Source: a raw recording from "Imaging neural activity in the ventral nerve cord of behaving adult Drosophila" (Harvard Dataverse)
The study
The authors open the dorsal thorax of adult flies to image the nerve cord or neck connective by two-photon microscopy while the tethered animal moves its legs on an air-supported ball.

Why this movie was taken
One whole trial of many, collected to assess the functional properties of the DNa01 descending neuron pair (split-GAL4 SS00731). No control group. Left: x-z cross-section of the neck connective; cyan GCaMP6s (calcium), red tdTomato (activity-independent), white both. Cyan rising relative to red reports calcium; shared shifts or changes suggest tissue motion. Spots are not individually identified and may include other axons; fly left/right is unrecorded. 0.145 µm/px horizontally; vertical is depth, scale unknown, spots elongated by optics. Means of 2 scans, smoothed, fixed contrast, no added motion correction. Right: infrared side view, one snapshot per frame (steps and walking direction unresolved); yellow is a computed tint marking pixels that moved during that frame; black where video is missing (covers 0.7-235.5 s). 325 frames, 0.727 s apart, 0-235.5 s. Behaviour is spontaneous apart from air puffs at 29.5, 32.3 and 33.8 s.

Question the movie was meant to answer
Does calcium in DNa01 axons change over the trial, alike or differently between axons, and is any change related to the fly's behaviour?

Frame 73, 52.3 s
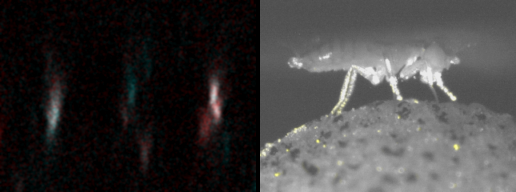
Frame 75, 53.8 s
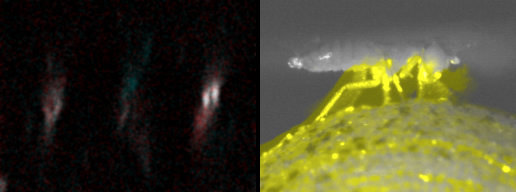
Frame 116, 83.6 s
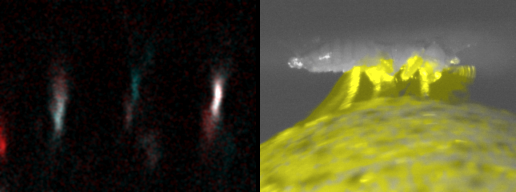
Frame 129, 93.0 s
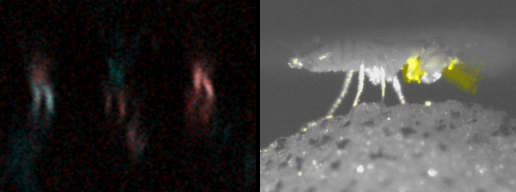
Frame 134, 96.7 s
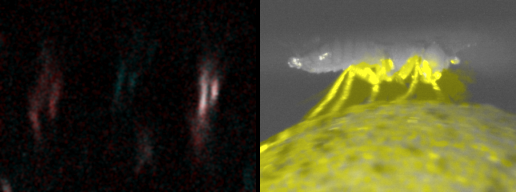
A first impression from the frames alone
A thin GCaMP-only process on one side of the connective follows the large axon on the opposite side. Seen: this faint profile is visible when the opposite axon is GCaMP-rich (46.5, 60.3, 93.0-93.8, 207.9 s) and hard to see during most of the time its own neighbour dominates. The earlier summary gave a correlation of about 0.7 with the far axon and none with its neighbour. Inference: it could be a thin axon of another cell type sharing input with the far DNa01, or a descending or ascending process carrying that side's signal across the midline. The notes do not explain why it lacks visible tdTomato. It is dim, and tissue shifts can move it in and out of the section. Matched bilateral drive that crosses the midline would be new structure in this line's functional map.

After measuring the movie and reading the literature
A faint nerve fibre echoes the opposite-side neuron
In one trial of one fly, a thin fibre-like spot beside a large steering-neuron axon brightened in 14 of 15 activity peaks of the matching axon on the other side of the neck and did not follow its own neighbour; it is probably a separate, weakly labelled cell, but this did not clearly repeat in two other flies.

First, what does not support a general claim: the effect is strong in one trial of one fly and has no robust repeat in three movies of two other flies. No second trial of this fly was available, and neither cell identity nor turning direction can be tested here.

DNa01 is a pair of descending neurons, one per side, whose imbalance goes with turning. In this trial the two big axons are nearly independent (r=-0.16), so one can ask which side an extra fibre belongs to.

The first reader's faint profile is there: a thin GCaMP streak deep and lateral to the right axon. After alignment on tdTomato, a map of every pixel against the left axon picks out this one compact spot outside that axon, in both halves of the movie. It follows the far axon with r=0.68 and its neighbour with -0.06. It rises with 14 of 15 far-axon peaks, while three control positions rise with 5 or 6 of 15, and it rises with only 5 of 12 neighbour peaks. The link survives regression of displacement, red, neighbour and motion (0.61-0.66) and holds in barely displaced frames (0.72). None of 162 other positions exceeds 0.21. It is weaker in the middle fifth (0.24), and in the last fifth the neighbour correlates too (0.44).

The profile has no detectable tdTomato. Adding red at the far axon's ratio raises the measure to 0.008; the data give -0.0009. That argues against a branch or a ghost of the far axon, unless a thin branch excludes tdTomato. Averaging two scans doubles the axons by a few pixels, in both colours. It cannot carry a green-only signal about 170 px across, or create far-side timing. A single x-z section cannot show whether this is one axon or several fine neurites.

The better reading, inferred, is a separate weakly labelled cell. This line labels off-target ascending neurons and sometimes a second descending neuron per hemisphere. Steering neurons with crossed axons, turn-coding ascending neurons and contralateral turn-coding descending axons are known.

In fly2 a similar profile beside the left axon gives partial r 0.22 and 0.17 with the far axon, but the halves disagree (0.01/0.37; 0.27/0.07), and in one trial 6 of 81 other positions do as well. Fly3's profile has no far preference. The big axons co-vary in both flies, so these tests are weak. The main fly's left mirror-like spot follows neither axon.

The source-paper passages read use one left and one right ROI and report no third fibre. I score this as a new case of a known kind. The main fly's other trials or single-cell labelling of SS00731 would decide.

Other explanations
Midline-crossing branch of the far DNa01: FOR, same time course. AGAINST, injected red at the far axon's ratio would be seen (+0.008 expected, -0.0009 found), and connectome data restrict DNa01 to one side of the cord. It survives only if a thin branch excludes tdTomato. ~7%.
Optical or electronic ghost of the far axon: FOR, zero lag. AGAINST, the far axon's constant red would ghost too; no such hotspot in fly3 with a bright, modulated left axon. ~3%.
Tissue displacement: AGAINST, survives regression and the small-shift subset; nearby positions do not show it. Out-of-plane motion is not measured directly. ~4%.
Neighbour bleed or general walking signal: AGAINST, medial controls follow the neighbour, this does not; motion regression leaves 0.61-0.62. ~2%.
Several fine neurites or local neuropil rather than one axon: not excluded by this resolution. ~9%.

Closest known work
Nearest: PMC12279373 (opened at passages): SS00731 has off-target expression in some ascending, prothoracic and a few brain neurons and occasionally two descending neurons per hemisphere; DNa01 is restricted to one side of the cord. Same: the line, so extra axons are expected. Differs: no activity of those cells in the passages read. What is left as new: that one such profile is locked to the contralateral DNa01 in one trial.
PMC12778575 (opened at passages): DNa01 and DNg13 both report ipsiversive steering and DNg13 axons cross, predicting an axon active with the opposite DNa01. Differs: imaged in separate lines; SS00731 is not shown to label DNg13.
PMC10076225 (opened at passages): turn-coding ascending pairs (SS51046) imaged in the neck connective by the same group and likened to DNa01; other lines, not imaged with DNa01.
PMC9605690 (opened at passages): ipsi- and contralateral turn-encoding descending axons on each side, ipsilaterally enriched; population line.
PMC13384506 (opened at passages): DNg13 crosses in the brain; DNa13 resembles DNa01 in the cord.
PMC6019073 (opened at passages): 69 descending neurons, 44 types, descend contralaterally.
PMC6197219 (opened at passages): source paper.

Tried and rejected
The GCaMP-only spot at (236,127), the left mirror-like spot (31,118) and the midline cyan profile follow neither axon (all |r| about 0.1 or less). A fly2 deep spot at (205,165) follows its near axon, probably its tail. Fly2 was first read as a weak repeat; halves and random positions did not sustain that. The first expected-red figure (0.018) was on a different scale from the bump measure; injection replaced it with 0.008. The lower-left negative patch in the map against the right axon probably reflects the ~20 px image shift around grooming (inference). Saturation: unsaturated halo ratios give the same result (0.59 / -0.16).

